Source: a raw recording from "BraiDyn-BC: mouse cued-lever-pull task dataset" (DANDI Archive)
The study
The collection pairs wide-field calcium imaging of mouse dorsal cortex with behavioural measurements over 15 sessions in which 25 water-restricted, head-fixed mice learned to pull a lever with the right forelimb within 1 s of a tone and hold it for water. It was made to relate cortex-wide activity to movement and learning.

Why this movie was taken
It is one unselected excerpt, possibly uneventful, from training day 3 (38 of 83 trials rewarded) of awake female VG1-GC#127 (VGluT1-Cre::Ai162, 195 days). GCaMP6s in excitatory neurons reports population calcium through intact skull, not single cells. Left panel: blue-excited fluorescence, fixed contrast. Right: blue minus violet dF/F, against each pixel's 25th percentile in this clip, -6.0% (black) to +28.4% (white); some blood-flow signal remains on vessels. Olfactory bulbs top, visual cortex bottom, left hemisphere left. 199 frames, 0-59.4 s, about 0.3 s apart, each averaging 9 raw frames, which blurs fast events. Scale not recorded. Tones: 3.8 s (missed) and 19.1 s (successful pull; water 19.9 s). Pulling and licking bouts also occur outside trials, the longest about 21-29 s. Body movement was logged in 2 s means.

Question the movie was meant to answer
How does activity across dorsal cortex vary over this minute, where, and does it relate to tones, pulls, licking, water or body movement?

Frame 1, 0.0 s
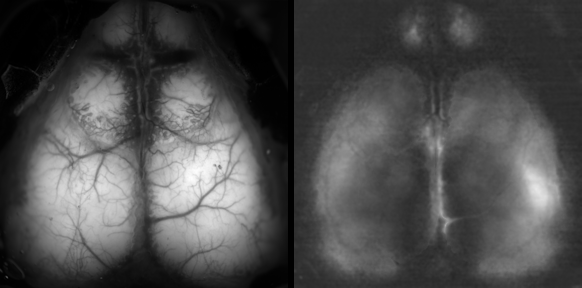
Excitatory (VGluT1) neurons across both hemispheres carry GCaMP6s, so the signal at each point pools calcium from many cell bodies, dendrites and axons, mostly in the upper layers. Olfactory bulbs lie in front, then frontal motor areas, somatosensory cortex at the middle and sides, retrosplenial cortex along the midline and visual cortex behind. These areas are linked by corticocortical, callosal and thalamic loops, and in other work movement and arousal drive much of their shared activity. The clip asks how these populations behave around two tones, a rewarded pull, and pulling or licking outside trials in a mouse still learning the task.

Before any tone, the cortex is unevenly active. Lateral populations sit above their low reference on both sides, strongest in a patch of right posterolateral cortex, probably posterior barrel or neighbouring auditory cortex. Medial parietal and retrosplenial cortex stay near baseline, while both olfactory bulbs are moderately raised, perhaps with sniffing. The one-sided patch could reflect whisker or facial input, or spontaneous activity; one frame cannot decide. The sharp midline streak and its branch follow the sagittal sinus and a draining vein, so they probably report residual blood signal rather than neuronal firing.

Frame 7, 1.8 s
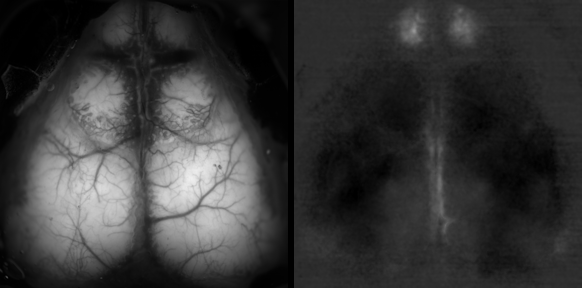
Excitatory populations across both hemispheres finish a shared active episode and fall quiet before any tone. The right posterolateral patch holds at first, then weakens as posterior cortex, probably visual areas, rises, first on the left and by 0.9 s on both sides. From there nearly the whole cortex drops in about 0.6 s, and by 1.8 s lateral somatosensory and frontal populations lie below their reference, while medial posterior cortex falls less. The lateral-to-posterior handover and near-matched hemispheres suggest spontaneous activity spreading through corticocortical and callosal links, followed by a common loss of drive, as in quiet wakefulness in other work. An unseen movement ending could also do this. Because GCaMP6s decays slowly, firing probably stopped earlier than the signal did.

The olfactory bulbs do not follow: the left dips, then recovers, and both stay raised, consistent with separate, perhaps sniff-driven input. The midline streak also persists through the cortical drop, supporting its vascular reading.

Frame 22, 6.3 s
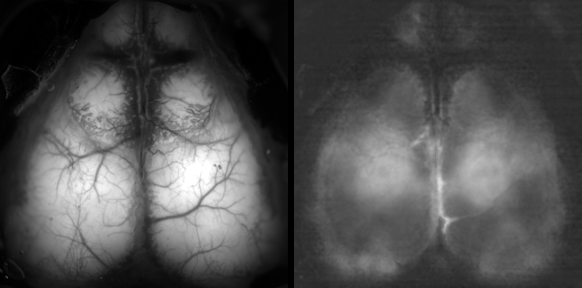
Excitatory populations pass through another shared rise and silence, then reactivate as the mouse starts a logged pulling bout outside any trial. Activity returns by 2.4 s and is broad by 3.3 s, with no pull or lick logged, before the missed tone at 3.8 s. By 4.2 s, somatosensory and lateral frontal populations are well below reference on both sides. A posterolateral patch in each hemisphere, perhaps auditory cortex, still stands out at 3.6-3.9 s but is nearly gone by 4.2 s. It was already separating from its falling surroundings largely before the tone, and the two sides then change little and in opposite directions, so leftover activity is likelier than a tone response.

The recovery starts in frontal motor, retrosplenial and lateral cortex at 5.4 s, just before the lever moves at 5.7 s, with a small somatosensory spot on each side still silent. By 6.0 s those spots lead at about 15%, probably hindlimb and trunk cortex, fitting bracing or bodily feedback as pulling begins. Coming about 2 s after the tone, this belongs to the pull rather than to the sound.

Olfactory bulb activity outlasts the silence and fades as cortex recovers. The sinus and vein brighten at 2.4 and 6.3 s, probably from venous pressure or volume changes.

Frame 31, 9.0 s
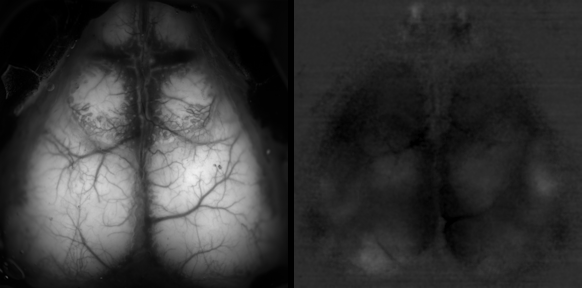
Excitatory populations run through a broad active episode during the logged pulling (5.7-7.5 s) and licking (6.4-7.3 s), which narrows to paired somatosensory foci before both hemispheres fall quiet. Frontal motor and lateral cortex peak near 6.9 s, while medial somatosensory patches, probably hindlimb and trunk cortex, climb to about 18% on the left and 23% on the right by 7.2 s and then stand out as frontal activity fades. The patches hold until the pull ends and fall only after 8.1 s; by 9.0 s most cortex lies below reference. The left posterior visual area and a small right lateral patch outlast the collapse. Body movement over these seconds is 1.8 times the session average, so movement drive followed by limb or postural feedback explains the order better than a spontaneous wave, although which limbs moved is not recorded.

The bulbs nearly lose their signal at 7.2 s, recover as cortex declines, then weaken again, so they do not simply follow cortex.

The sinus and its branch brighten at 6.6 s, then the veins turn dark by 8.4 s, consistent with a delayed blood-volume rise; this may exaggerate the cortical trough.

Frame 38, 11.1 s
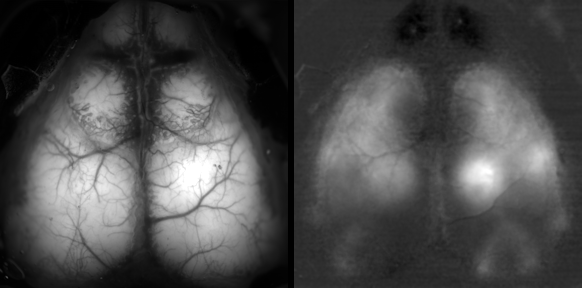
Excitatory populations stay silent until about 9.9 s, deepest in lateral somatosensory cortex, then reactivate together on both sides as the mouse licks (10.3-11.0 s) and pulls (10.6-11.2 s) without a tone. The right lateral and left visual patches outlast the trough, so the silence is not total. Cortex is near reference at 10.2 s, and by 10.5 s frontal motor, lateral and medial somatosensory areas rise together in both hemispheres, so no order can be read at 0.3 s steps. The medial foci, probably hindlimb and trunk cortex, then keep climbing; by 11.1 s the right one reaches 24% against 13% on the left, with a second right lateral focus. The asymmetry could reflect stronger left-sided limb or trunk feedback, perhaps from bracing while the right forelimb pulls. Right visual cortex forms a weak arch, perhaps higher areas around a quieter primary area.

The sinus begins brightening at 10.2 s, peaks at 10.5 s with lick onset and fades by 11.1 s. That is too early for a blood response to this surge, favouring a venous pressure or volume change as the body moves. The bulbs are already below reference in the silence and stay there through the surge.

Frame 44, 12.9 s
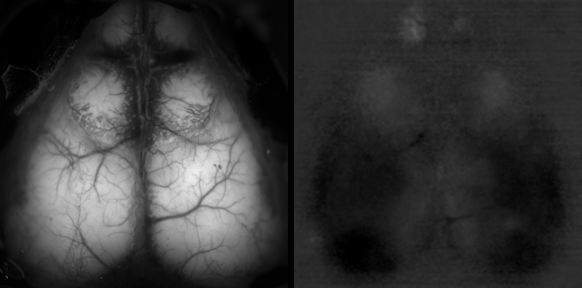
Excitatory populations end this episode in two stages as the logged pull stops at 11.2 s, with a weak activation strongest near the midline before the next trough. Frontal activity fades first by 11.7 s, while the paired medial somatosensory foci and a left focus in front of them, perhaps forelimb cortex, persist to 12.0 s. The right medial focus stays dominant (19% against 12% at 11.7 s), fitting lingering limb or trunk feedback, although slow GCaMP6s decay also prolongs the strongest response. By 12.3 s medial frontal cortex, quiet moments before, rises to about 5% with retrosplenial and some lateral cortex on both sides as the foci collapse. No pull or lick is logged then, and in other work these midline areas are strongly interconnected, so this is probably a separate spontaneous event. By 12.9 s only faint frontal activity remains; lateral somatosensory and especially left visual cortex are below reference.

The bulbs recover from their dip and peak at 12.0-12.3 s, about a second after the pull ended and as cortex falls, through an unknown cause; a change in sniffing is possible.

Draining veins darken from 11.4 to 12.0 s, consistent with delayed blood-volume change.

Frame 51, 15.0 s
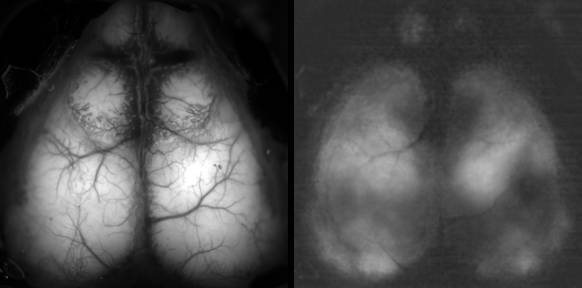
Excitatory populations fall into their deepest shared silence so far, then reactivate on both sides with a short pull (13.7-14.1 s) and licking (13.8-14.4 s), well before the second tone. Lateral somatosensory and visual cortex bottom out around 13.2-13.5 s, while medial cortex falls less and a small right lateral focus reappears. Frontal, lateral and retrosplenial areas recover together at 13.8 s, and frontal and lateral cortex are broadly active by 14.4 s, when the medial somatosensory foci (13-16%) already exceed frontal cortex (9%). By 15.0 s the right focus extends forward and laterally, perhaps from trunk and limb toward face cortex, and posterior visual areas have joined.

The sinus and its tributaries flare at 13.8 s with the first contact, ahead of most of the cortical surge, and normalise by 14.7 s, fitting a venous pressure or volume change as the body moves. Body movement is about twice the session average from 14 s, so the foci outlasting the brief pull may report continued trunk or limb movement that the lever does not register.

The bulbs dip at 14.4-14.7 s, but the left recovers while cortex is still active, so they do not simply oppose it.

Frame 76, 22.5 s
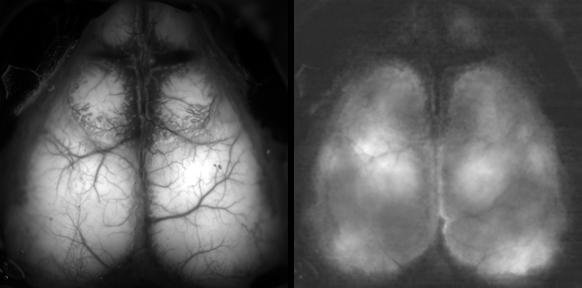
Excitatory populations pass through three states: a strong medial somatosensory response to a pull, a lateral state spanning the second tone, and broad recruitment as licking and pulling begin. With the brief pull at 15.3 s the right medial focus reaches about 27%, its strongest so far, and visual cortex follows on both sides. From 17.1 s a matched band from frontal motor to far lateral cortex, probably face and whisker areas, replaces it and peaks near 25% by 18.3 s while medial parietal cortex stays quiet. No pull or lick is logged then, so other orofacial movement or arousal could drive it; the tone cannot.

At the tone (19.1 s) no area steps up clearly, and around the successful pull and water (19.9 s) there is no distinct left forelimb focus. Lateral and frontal activity instead falls into a dip at 20.7-21.0 s, while visual cortex climbs, the right to 27%, perhaps from visual input or arousal after reward. Licking from 21.3 s and pulling from 21.7 s bring frontal cortex back to about 13%, then the paired foci and a left focus stronger than its partner (22% against 12% at 22.5 s). Its place in front of and lateral to the medial focus matches the mapped step from hindlimb to forelimb cortex (PMC10097678), fitting right-forelimb pulling.

The sinus flares at bout onset, supporting a movement-related vascular origin. The left bulb dips at 19.8 s as the right stays higher, so the bulbs need not share one drive.

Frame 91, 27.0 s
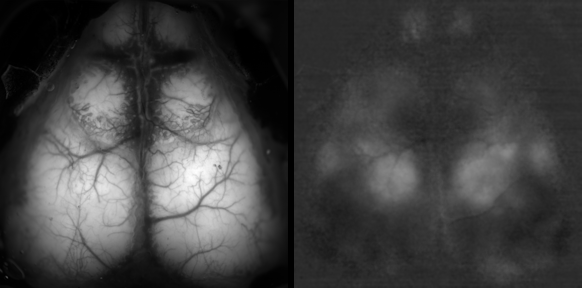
Excitatory populations narrow from broad activation to a sustained limb and trunk pattern during the pulling and licking bout. The left probable forelimb focus collapses by 23.4 s and stays weak although pulling is logged continuously, so it may mark bout onset or a particular pull rather than the whole bout. Frontal activity fades next and posterior visual activity declines by 26.4 s, when medial frontal cortex is back near reference.

The paired medial somatosensory foci fall from about 20% to 14% by 23.4 s but then hold at 10-15% for over 3 s, too long and too steady for GCaMP6s decay alone. Continuing firing is therefore likely, probably fed by hindlimb, trunk or postural input as the mouse braces; body movement stays at 1.1-1.3 times the session average, though posture itself is not recorded. The right focus still extends forward and laterally. Lateral foci, right stronger, weaken but persist. No shared silence interrupts this, in keeping with movement that does not stop.

Both bulbs rise by 24.0 s, left stronger, and fade by 27.0 s, probably driven separately. The sinus flare subsides and the left draining vein darkens around 24 s, consistent with delayed blood-volume change.

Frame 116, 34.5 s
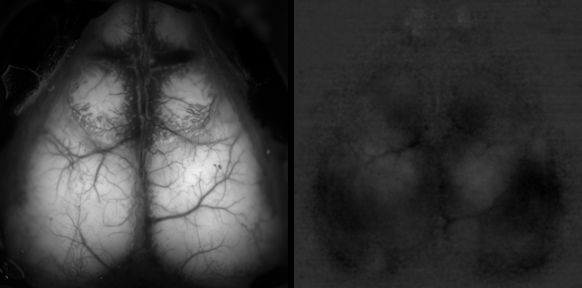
Excitatory populations release the sustained limb and trunk pattern as the long bout ends at 28.7 s, then surge again with the next logged bout. The paired medial somatosensory foci hold at 8-10% while pulling lasts and weaken by 29.4 s, left first, while visual cortex rises on both sides, left stronger. By 30.6 s the foci are gone, leaving visual activity and small lateral foci. Body movement from 30 to 32 s is only 0.1 of the session average, so this posterior activity belongs to stillness and may be spontaneous once movement input falls; visual input is also possible.

Pulling and licking resume together at 31.9 s without a tone. Activity is broad but weak at 32.1 s, when the sinus and its tributaries flare strongly, and by 33.0-33.3 s frontal motor cortex, the medial foci and a left probable forelimb focus are strong, with right visual cortex still active. The flare therefore marks bout onset, while the cortical surge builds through the bout. At 34.5 s, a second after contact ends, both hemispheres are quiet, lateral cortex lowest, with faint medial remnants. Draining veins are dark, so blood volume may deepen this trough.

The bulbs are raised at 28.2 s with the foci active but near reference from 32.4 to 33.6 s, so no fixed opposing phase holds.

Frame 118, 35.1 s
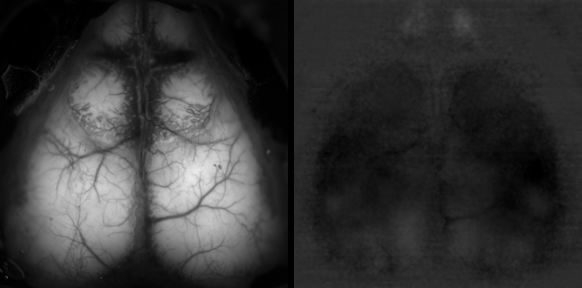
Excitatory populations complete the shared silence, while posterior medial cortex begins to separate from it. The medial somatosensory remnants go first on the left by 34.8 s, and the right is only a faint trace at 35.1 s, so the usually stronger right focus again outlasts its partner. Frontal motor cortex sinks below reference on both sides and lateral somatosensory cortex stays lowest, consistent with limb or postural drive ending while GCaMP6s decays. Residual blood volume may still deepen the trough, since the right draining vein remains dark.

Against this fall, a weak paired rise appears beside the posterior midline, probably medial visual or neighbouring retrosplenial cortex, visible on the left first and on both sides by 35.1 s. Small posterolateral foci also emerge in both hemispheres. This resembles the earlier handovers to posterior cortex and, with no tone here, is probably spontaneous, though visual input is possible.

Both bulbs rise, right stronger, perhaps with sniffing.

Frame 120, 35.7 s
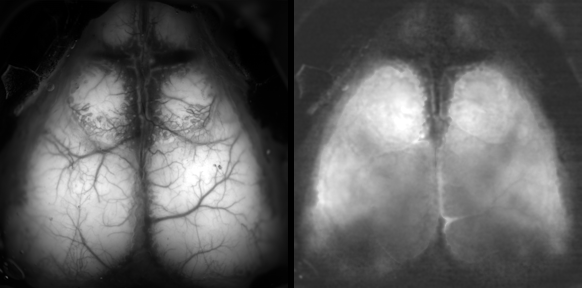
Excitatory populations leave the shared silence abruptly, with frontal motor and lateral cortex recruited together on both sides within 0.6 s, just as licking (35.7 s) and pulling (35.8 s) start. Both regions are already near 9% at 35.4 s, before the first logged contact. By 35.7 s left frontal motor cortex reaches about 24%, among the strongest responses so far, peaking in its posterior medial part and exceeding the right (20%), while medial parietal and visual cortex lag. The weak posterior rise therefore does not grow into a posterior wave. The lateral bands probably include face and whisker cortex; the medial somatosensory areas rise less (about 14%) and have not yet emerged as paired foci. With no tone here, this is a self-initiated action, and the left bias would fit right-forelimb use, though arousal could also recruit both hemispheres.

The sinus and its branch are still dark at 35.4 s and flare only at 35.7 s, so here cortex starts before the vascular change. The cortical rise appears in the calcium-sensitive light with little change in the violet reference, so residual motion is an unlikely source of its size. The bulbs do not join the surge.

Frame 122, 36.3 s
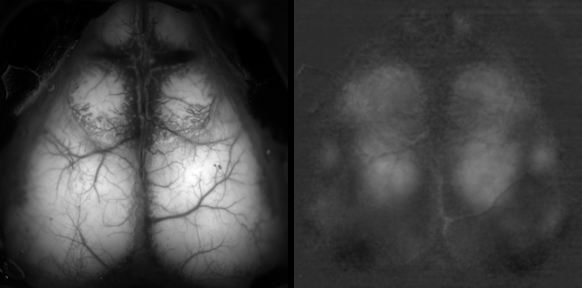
Excitatory populations hand over from the frontal and lateral surge to the medial somatosensory foci, probably hindlimb and trunk cortex, while logged pulling and licking continue. Frontal motor cortex and the lateral bands lose about half their signal by 36.0 s and half again by 36.3 s. The paired foci take shape at 36.0 s and hold at about 10% as their surroundings fall, so continued firing there is likely. The right focus covers more cortex, but the two are equally strong, and a small lateral focus remains on each side, right stronger. With the lever still being pulled, this fits limb or postural feedback outlasting a brief burst of motor activity at action onset.

The steep frontal fall suggests that this burst was short and synchronous, with little firing after it. The left frontal bias is gone by 36.3 s, so any link to right-forelimb use is confined to the onset. Posterior visual cortex drops slightly below reference, while the right bulb stays faintly raised.

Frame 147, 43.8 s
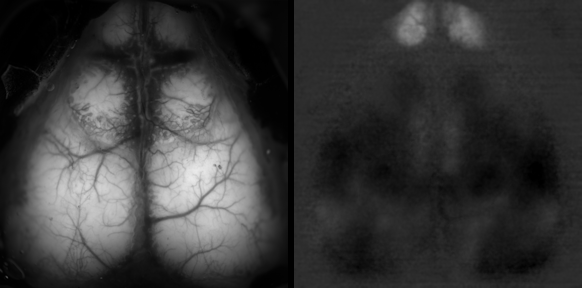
Excitatory populations follow the end of one bout into silence and a brief isolated burst, then surge with the next bout, all without a tone. Pulling stops at 37.1 s; by 37.5 s the paired medial foci weaken, lateral somatosensory cortex is below reference and visual patches rise, left stronger. At 38.1 s medial frontal motor cortex on both sides and right posterolateral cortex flash to about 10% and are gone by 38.7 s. A lick and short pull at 38.9 s bring almost no cortical response; the flash may belong to preparing that contact or be spontaneous.

At 40.2 s the foci, especially the left, are among the deepest points as lateral frontal cortex starts recovering. With licking and pulling from 41.0 s, frontal motor and lateral areas lead at 41.1-41.4 s and the foci peak at 42.0-42.3 s (right 15%, left 11%), lasting until pulling ends at 43.0 s. This is one of the clearer cases of motor activity before limb or trunk feedback. By 43.8 s silence returns, largely sparing paired strips beside the midline, probably medial motor or retrosplenial cortex.

The bulbs are near reference at surge onset but climb from 42.3 s to about 10% at 43.2-43.8 s, as pulling ends, suggesting changed sniffing after movement. The sinus flare at 41.1 s is small.

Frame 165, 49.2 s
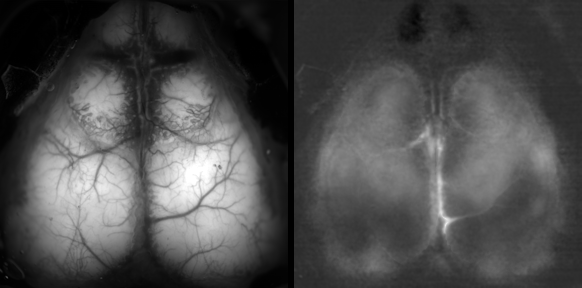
Excitatory populations move from a midline-weighted state through one full surge with a logged bout, then start another. The strips beside the midline strengthen by 44.7 s to 2-3%, extending from medial frontal through retrosplenial cortex, while the paired medial somatosensory foci are deep below reference. No pull or lick is logged, so this is probably an internal or preparatory state between actions.

Frontal motor and lateral cortex surge from 45.3 s as pulling (45.1-46.8 s) and a brief lick begin. By 46.5 s frontal activity has fallen and the foci hold at about 10% on both sides, with right visual cortex joining more than usual; they fade after 47.1 s, once the lever is released. Licking has stopped by 45.4 s while the foci persist, which favours limb or postural input over the tongue. Right visual activity outlasts the rest to 47.4 s; by 48.3 s frontal cortex is lowest, and a left lateral patch remains.

The 45.6 s surge comes with hardly any sinus flare, so surges need no vascular artefact. A strong flare at 48.9-49.2 s accompanies renewed frontal and lateral activation as licking and pulling restart.

The bulbs are low at both surge onsets but reach 9-13% at 46.5 s, again late in a pulling bout.

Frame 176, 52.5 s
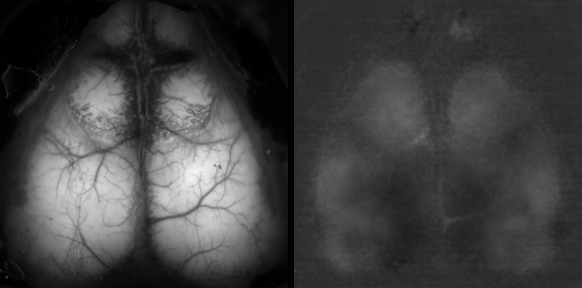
Excitatory populations extend the frontal and lateral surge into posterior cortex, narrow to the medial somatosensory foci, fall quiet, then begin again, all without a tone. By 49.8 s most of both hemispheres is active, and the far posterior edge, probably visual cortex, responds most strongly on the left (20-22%) and stays raised to 51.3 s. Visual input or movement-linked arousal could recruit it. Frontal activity falls by 50.4 s and licking has ended by 49.5 s, yet the paired foci, right stronger, hold at 10-14% until just after pulling stops at 51.1 s. This ties them to the pull and its posture more than to licking. Body movement is high, 1.6 times the session average, from 50 s.

The silence near 52.2 s is brief and incomplete, with right-sided remnants. By 52.5 s, as the next pull begins (52.7 s), frontal motor and lateral cortex rise on both sides while medial parietal cortex is low.

The sinus fades from 49.2 s as cortical activity spreads, so the two signals separate. The bulbs rise as frontal cortex falls, right stronger, and fade as it recovers.

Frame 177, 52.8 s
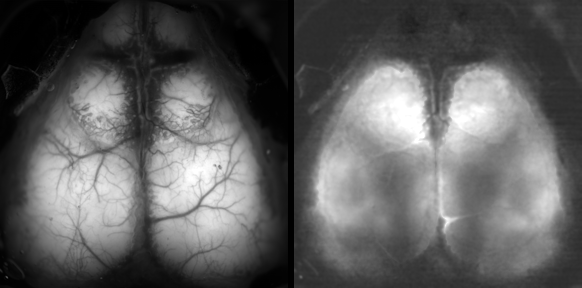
Excitatory populations turn the weak frontal and lateral start into one of the clip's strongest surges within about 0.3 s, as the lever moves (52.7 s) and licking starts (52.8 s) without a tone. Frontal motor cortex rises most on both sides, from about 5% to 25% on the left and 22% on the right, peaking in its posterior medial part, while the lateral bands, probably face and whisker cortex, reach 18-20%. Medial somatosensory cortex, probably hindlimb and trunk, lags at about 9%, so motor and face areas again lead a self-initiated action. Strips beside the midline, probably retrosplenial cortex, rise to about 15%, so these areas are not active only in the silences between surges.

The sinus and its branch brighten together with the cortex, probably a venous change as the body moves. The frontal rise is nearly absent from the violet reference, so it is mostly calcium signal rather than motion. The small left bias fits right-forelimb drive but remains weak evidence. The right bulb loses its weak signal.

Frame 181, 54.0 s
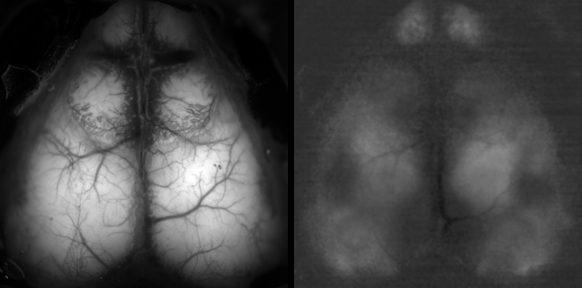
Excitatory populations hand the surge from frontal motor cortex to the paired medial somatosensory foci while logged pulling continues to 53.9 s, again without a tone. Frontal cortex falls from about 24% to 12% within 0.6 s and to 3% by 54.0 s, suggesting a brief burst at action onset with little later firing. A right far-lateral focus, probably face or secondary somatosensory cortex, stands out at 53.1-53.4 s, during the last licks, then fades; its left counterpart is weaker, which could reflect one-sided facial input.

The medial foci stay near 10% throughout and so emerge from 53.4 s as their surroundings fall, right slightly stronger, fitting limb or trunk feedback while the lever is held. The left one extends forward and laterally, probably into forelimb cortex. Lateral patches, probably barrel cortex, fall most of the way to reference on both sides, while visual cortex stays raised, right first.

Both bulbs rise sharply only at 54.0 s, once frontal activity has gone and the lever is released. Veins darken over the same second, consistent with delayed blood-volume change.

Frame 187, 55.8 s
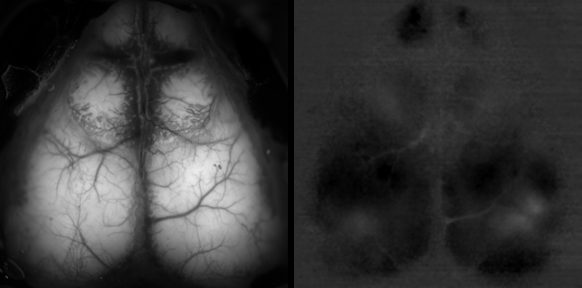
Excitatory populations lose the limb and trunk pattern soon after the pull ends (53.9 s) and fall into one of the clip's deepest shared silences, from which posterior cortex re-emerges first. The paired medial somatosensory foci fade together, with right lateral cortex slightly outlasting them at 54.6 s. Visual cortex, which rose right first, also falls right first. By 55.2 s lateral somatosensory and visual cortex lie far below reference, medial cortex less so. No pull or lick is logged, so the silence fits the withdrawal of movement-related drive.

From 55.5 s posterolateral patches appear on both sides, and by 55.8 s the right has two strong foci. They are probably higher visual or posterior association areas. The far posterior edge, probably primary visual cortex, stays low, so spontaneous corticocortical activity seems likelier than direct visual input. Frontal motor cortex only faintly recovers.

The veins lose their dark contrast by 54.3 s because the cortex around them falls; the sinus itself stays slightly below reference to 55.5 s, still compatible with delayed blood volume, which may deepen the trough. The bulbs outlast cortical activity, then drop below reference, left deeper, while most cortex is still silent.

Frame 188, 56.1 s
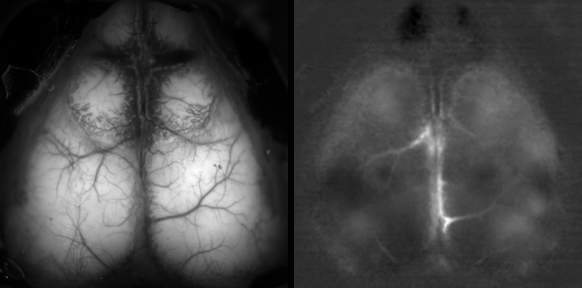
Excitatory populations begin leaving the deep silence, with frontal motor cortex and the far-lateral bands, probably face and whisker cortex, rising together on both sides within 0.3 s as licking (56.0 s) and pulling (56.1 s) start. The medial somatosensory areas, probably hindlimb and trunk, climb out of their trough but remain lower (2% against 6-7% in frontal cortex), so motor areas again lead slightly. No tone occurs, so this is another self-initiated action, about 3.6 s after the last one. The right posterolateral foci soften instead of growing into a posterior wave, as at 35.7 s, while the far posterior edge recovers from its trough.

The sinus and its tributaries flare to about 19%, far more than the cortex, which is still only moderately active. This fits a venous pressure or volume change at movement onset rather than a blood response to the surge. The bulbs stay below reference, left deeper, again low as frontal cortex recovers.

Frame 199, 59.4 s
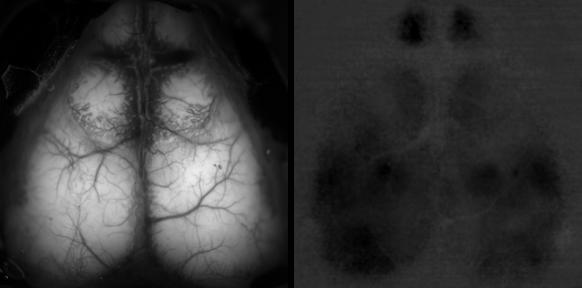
Excitatory populations complete the clip's last surge during the logged pull (56.1-58.2 s), then fall into a deep shared silence, with no tone. Frontal motor cortex and the far-lateral face and whisker bands peak near 56.7-57.0 s, when the medial somatosensory areas have already reached about 10%. By 57.6 s the paired foci dominate at 12%, the right covering more cortex, with weaker visual activity behind. The sinus flare has gone by 57.3 s, so the continuing cortical activity is not its artefact. Licking ends at 56.9 s and frontal cortex is low by 58.2 s, yet the foci hold until the lever is released, again fitting limb or postural feedback during the pull.

They then collapse by 58.8 s, leaving weak right posterior activity, and by 59.4 s have become local low points on both sides. Lost excitatory drive, perhaps with local inhibition, could explain this reversal; residual blood volume may deepen it. Lateral somatosensory and left visual cortex are also very low.

The bulbs partly recover, right more, as frontal cortex fades, but end below reference alongside silent cortex, so their link to movement is inconsistent here.

